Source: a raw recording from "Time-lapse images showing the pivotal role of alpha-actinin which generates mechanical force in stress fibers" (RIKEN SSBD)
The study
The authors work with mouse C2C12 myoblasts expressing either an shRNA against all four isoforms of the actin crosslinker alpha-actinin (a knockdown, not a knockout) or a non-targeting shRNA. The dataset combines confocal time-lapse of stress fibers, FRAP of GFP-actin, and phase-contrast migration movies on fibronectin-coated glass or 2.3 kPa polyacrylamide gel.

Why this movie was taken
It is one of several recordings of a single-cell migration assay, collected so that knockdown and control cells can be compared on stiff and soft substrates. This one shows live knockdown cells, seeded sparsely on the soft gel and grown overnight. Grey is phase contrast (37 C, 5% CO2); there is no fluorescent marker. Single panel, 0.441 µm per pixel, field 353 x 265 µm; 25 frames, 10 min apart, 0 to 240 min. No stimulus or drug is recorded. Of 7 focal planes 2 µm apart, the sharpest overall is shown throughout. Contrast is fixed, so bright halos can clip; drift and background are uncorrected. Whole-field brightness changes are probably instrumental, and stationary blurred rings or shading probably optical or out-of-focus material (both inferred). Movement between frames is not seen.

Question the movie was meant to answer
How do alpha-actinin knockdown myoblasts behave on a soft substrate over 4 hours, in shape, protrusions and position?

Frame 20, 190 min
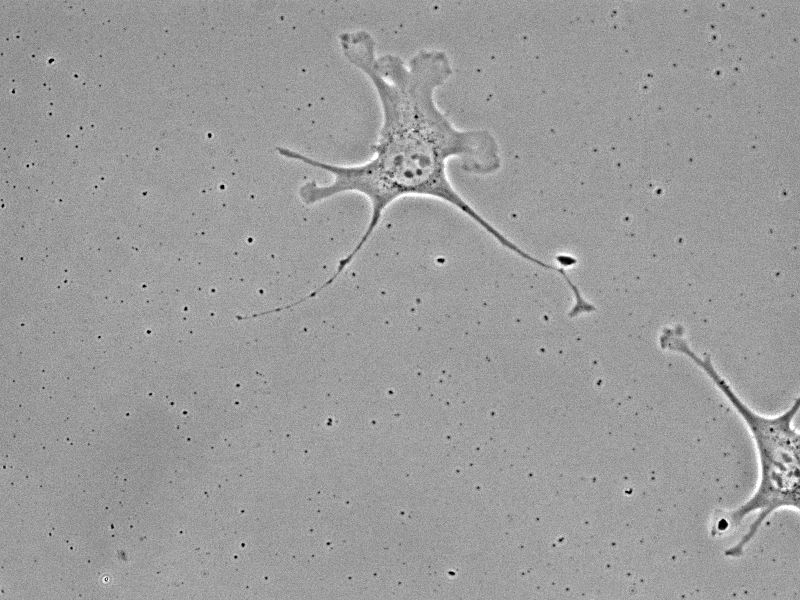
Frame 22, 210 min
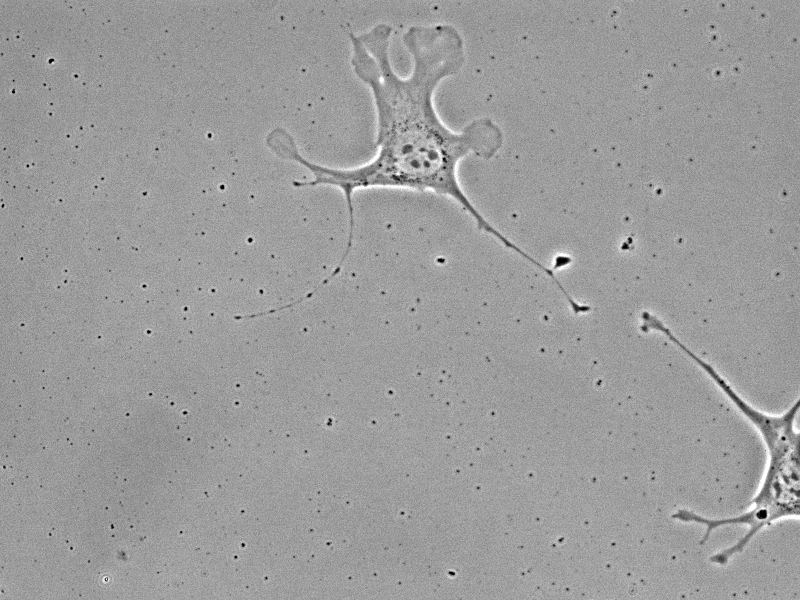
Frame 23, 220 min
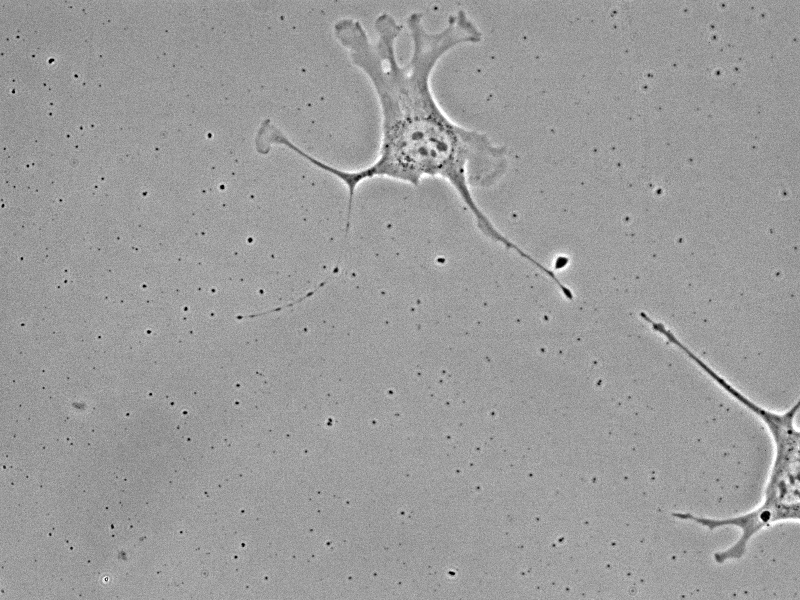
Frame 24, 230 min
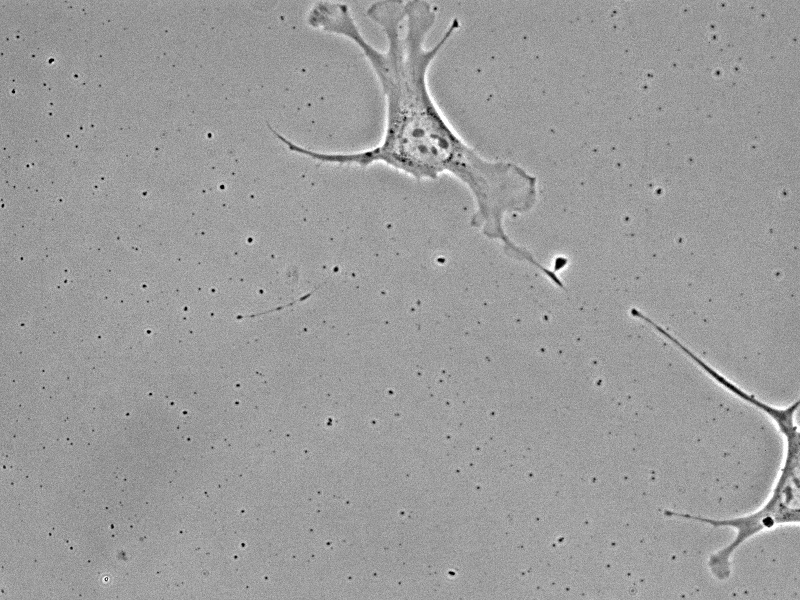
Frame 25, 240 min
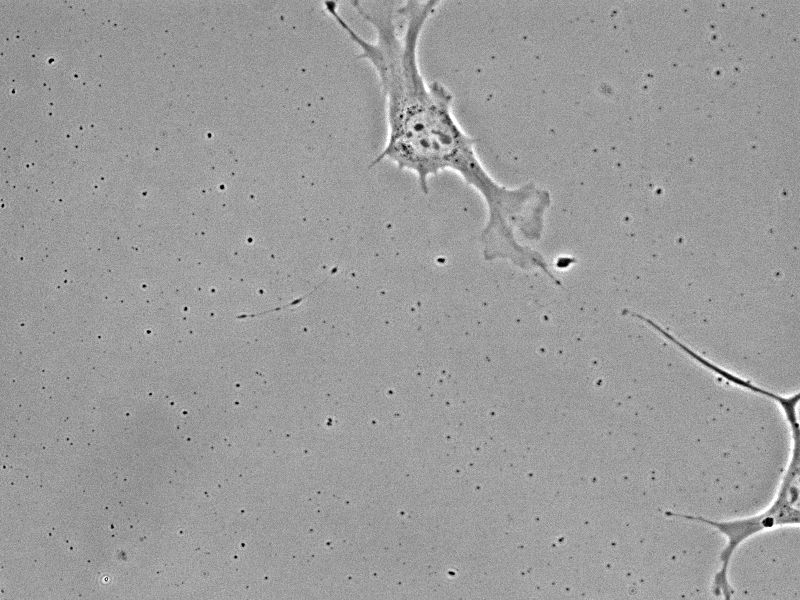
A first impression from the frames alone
The abandoned string keeps its curve and its beads keep moving, possibly coarsening. Seen: the arm's base slides sideways between 190 and 210 min and the thread takes a smooth bend. After the join thins or parts at 220 min, the string keeps that curve, its outer tip stays put, and an inner bead from 200-210 min remains as a fixed speck. Between 220 and 240 min several small beads become one larger bead, which seems to shift roughly 5 µm away from the cell (estimated by eye). Established: membrane tubes under tension can pearl, and small pearls can drain into larger ones; migrasomes can form on retraction fibers. Inference: a loose taut thread would straighten, so this one is probably stuck to the gel along its length while its lipid and cytoplasm stay fluid. Movement away from the cell argues against simple reeling-in and fits passive coarsening. Focus changes could hide small beads, and residual cargo transport is possible.

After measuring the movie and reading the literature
Beads slide along a thread shed by a cell
On one thread left on a soft gel by a moving muscle precursor cell, two beads near the broken end became one bead about 7 micrometres nearer the far tip within 20 minutes; sliding and merging beads on such threads are already described, and the cause here is untested.

What could not be tested comes first: there is no focal stack, faster sampling, membrane or cytosol label, or comparable control string. The cause below is inferred, from one string and three frames.

As this knockdown myoblast moved off, it left a thin arm on the soft gel. The first reader proposed that the abandoned string keeps its curve while small beads drain into larger ones. Beads do move and merge. The curve claim is half right: the outer 50 µm held its path within a pixel from 220 to 240 min, but that arc was older, and had shifted about 1.5 µm before 210 min. The new bend beside the cell is clear at 210 min and undetectable afterwards.

Beads at 7 and 50 µm from the tip stayed put; one near 19 µm wandered by 2-3 µm. Beads at 34 and 41 µm were replaced by one at 31, then 27 µm, and the inner edge of dark material retreated from 42 to 34 to 29 µm. Drift was 0.15 px at most, and gel specks were steady. The display keeps one of seven planes every 10 minutes: steady specks argue against a plane change, but a lifted piece of string, or exchange of beads between frames, could mislead.

Bead volume is not settled. Summed darkness is level in a narrow band (438, 442, 421), rises slightly in a wider one and is spoiled by the halo in the widest. Still, pure merging should end near 36.6 µm, not 27 (inference). I therefore prefer retraction of the free inner end, sweeping contents into a bulb, at about 0.5.

Of six parted or detached pieces viewed across the dataset, five had an end that retreated: this one, two in 0204_4, one in 0207_12 and a smooth tail in control 0204_12. One, in this same movie, did not. Since a control tail did so, loss of alpha-actinin is not required. Beads also moved before parting and on attached strings, so detachment is not required for motion, which keeps transport and passive pearling alive. A trailing thread is barely above background and not continuous to the inner bead, so an emptied tether is only a possibility.

The likely source paper could not be opened. The nearest paper I opened, PMC9950420, already reports puncta that move along retraction fibres and coalesce; PMC11900186 reports bulges that travel and merge. What remains is a modest further example.

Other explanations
1. Passive pearling with coarsening (first reader), 0.22. For: two beads become one. Against: merging alone should end near the darkness-weighted mean (~36.6 µm), but the bead is at 27.3; outer beads do not coarsen. A tension gradient could add the drift. Bead volume could not be measured.
2. Residual transport or contraction of trapped actomyosin, 0.2. For: motion in both directions, tens of µm per frame, before parting. Against: no label; only one zone moved afterwards. Could be the force behind the preferred reading.
3. Focus, plane choice or drift, 0.05. Against: specks steady. Not excluded for a piece of string lifted off the gel.
4. Reeling in by the cell, 0.03. Against: motion is away from the cell and the join is undetectable.
5. Migrasome at the fixed 50 µm bead: untestable, no marker; does not explain sliding.

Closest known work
Nearest: PMC9950420 (opened by keyword): in living cells 'the small puncta could move along the retraction fibers and coalesce to bulge out'; swellings also move along model tubes. Same: bead sliding and merging. What is left as new: only its appearance in phase contrast on a parted C2C12 fibre, with the inner edge retreating outward; not shown to be a new mechanism.
PMC11900186 (opened by keyword): bulges on tubules are unstable, migrate to and merge with junctions. Same: directed bead travel and merging. Differs: three-way junctions, tension jump in pulled tubes.
PMC11347286 (opened by keyword): same knockdown cells; no strings in passages read.
PMC7617726, PMC11473597, PMC11706780: search hits only, not opened.

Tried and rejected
Drift and whole-field focus change: rejected. Bead-volume conservation: not established; the answer depends on band width. Bend persisting after 210 min: not found, though the same measure finds it at 210 min. Continuous thread to the inner bead after 220 min: not found at 43-47 µm; this corrects my first draft. Knockdown against control: not usable, no comparable beaded string in 2 controls. Right-hand fragment of the main movie: no end retreat at 110-140 min, then re-contacted by the cell.

